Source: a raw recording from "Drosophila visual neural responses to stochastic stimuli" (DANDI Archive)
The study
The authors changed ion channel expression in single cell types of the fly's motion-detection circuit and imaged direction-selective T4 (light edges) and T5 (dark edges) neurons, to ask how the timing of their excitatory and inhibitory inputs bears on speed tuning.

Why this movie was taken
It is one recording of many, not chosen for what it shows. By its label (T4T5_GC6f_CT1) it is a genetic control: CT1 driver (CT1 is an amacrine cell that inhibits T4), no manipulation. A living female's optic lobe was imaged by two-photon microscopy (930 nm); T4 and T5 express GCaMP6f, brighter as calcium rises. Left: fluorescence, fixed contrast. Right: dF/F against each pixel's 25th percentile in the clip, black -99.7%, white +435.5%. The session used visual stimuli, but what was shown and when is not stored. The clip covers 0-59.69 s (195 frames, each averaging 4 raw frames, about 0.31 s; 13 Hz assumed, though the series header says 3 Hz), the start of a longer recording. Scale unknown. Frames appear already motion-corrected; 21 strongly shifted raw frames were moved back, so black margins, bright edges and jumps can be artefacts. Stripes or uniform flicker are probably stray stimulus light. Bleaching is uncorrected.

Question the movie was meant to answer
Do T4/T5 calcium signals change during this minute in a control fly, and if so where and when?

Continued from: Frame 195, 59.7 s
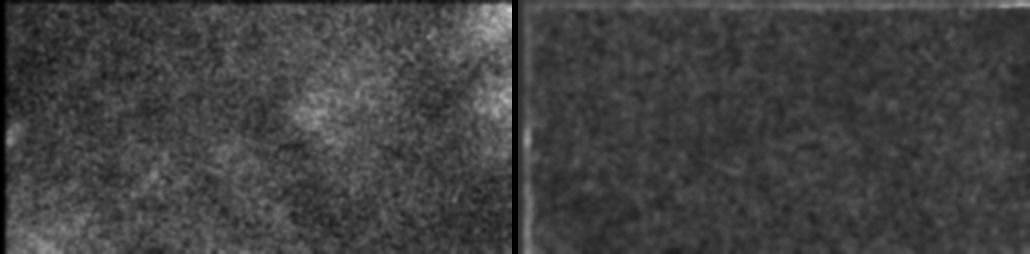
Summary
T4 and T5 neurons detect moving light and dark edges by comparing excitatory and inhibitory inputs from neighbouring points in space. Preferred motion depolarizes them, calcium enters and GCaMP6f brightens. From other work, CT1 is a GABAergic cell whose responses are spatially confined (PMC8371135); here it carries only the driver, so its inhibition should be intact.

Four travelling waves of T4/T5 activity cross the neuropil, each in about 1 to 2.5 s: near 11.7-13.2, 23.7-25.2, 33.2-35.7 and 46.2-47.4 s. The first two run one way and the last two the opposite way. Processes brighten ahead of the front and lose about half their signal in roughly 0.3 s behind it, while the original cluster and, when in view, the far-edge tissue stay in place. Missing data near 12 and 35 s probably come from alignment that followed the bright front.

The whole field also brightens and dims evenly: up from 7.4 to 13 s, down from 21 to 26 s, up from 32.6 to 38.5 s, down from 47 to 50 s and up again from 56 s. The increase is equal in dim and bright tissue, so it is probably stray screen light. Waves come during these changes, and the cells are mostly quiet on the steady levels between. The original cluster was also active at the start, from 8 to 12.6 s, and briefly with the third and fourth waves and at 58.2 s.

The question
Yes. Local calcium signals very probably change, in four waves reaching about 5, 3, 4 and 2 dF/F in turn, and in smaller events in the original cluster, in a patch at 28.3-28.9 s and possibly in one corner. Four other control flies are active at nearly the same four times, and in three of them the activity also reverses direction between the second and third events. A shared stimulus of moving light and dark edges explains this better than brain movement. The stimulus itself is not stored, so the edges are inferred. Small shifts and focus changes remain, and the frame rate is uncertain, so the movie cannot measure tuning, response speed or CT1's effect, nor separate T4 from T5 directly.

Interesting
1. Waves that run the same way occupy more of the same tissue (map correlations 0.49 and 0.58) than waves that run opposite ways (0.31 or less), whether the light is rising or falling. T4 and T5 cells with the same preferred direction share a lobula plate layer (PMC5582866), so two oppositely tuned groups may lie in this plane. Confidence is moderate, because some frames lack data. Stimulus records and layer-resolved imaging would test it.

2. The two waves during falling light are weaker than those during rising light. Fewer T5 than T4 processes in this plane, or weaker responses to dark edges, could cause this. Confidence is low, since two of the peaks saturate the display and there are only two waves of each kind. Drivers for T4 or T5 alone would decide.

3. The original cluster responds for over four seconds early in the first light rise and again at 58.2 s, but only briefly with the third and fourth waves and not with the second. Its cells may view a different part of the screen, or prefer a different feature, from the tissue the waves cross. Confidence is low. Mapping receptive fields with small bars would show which.

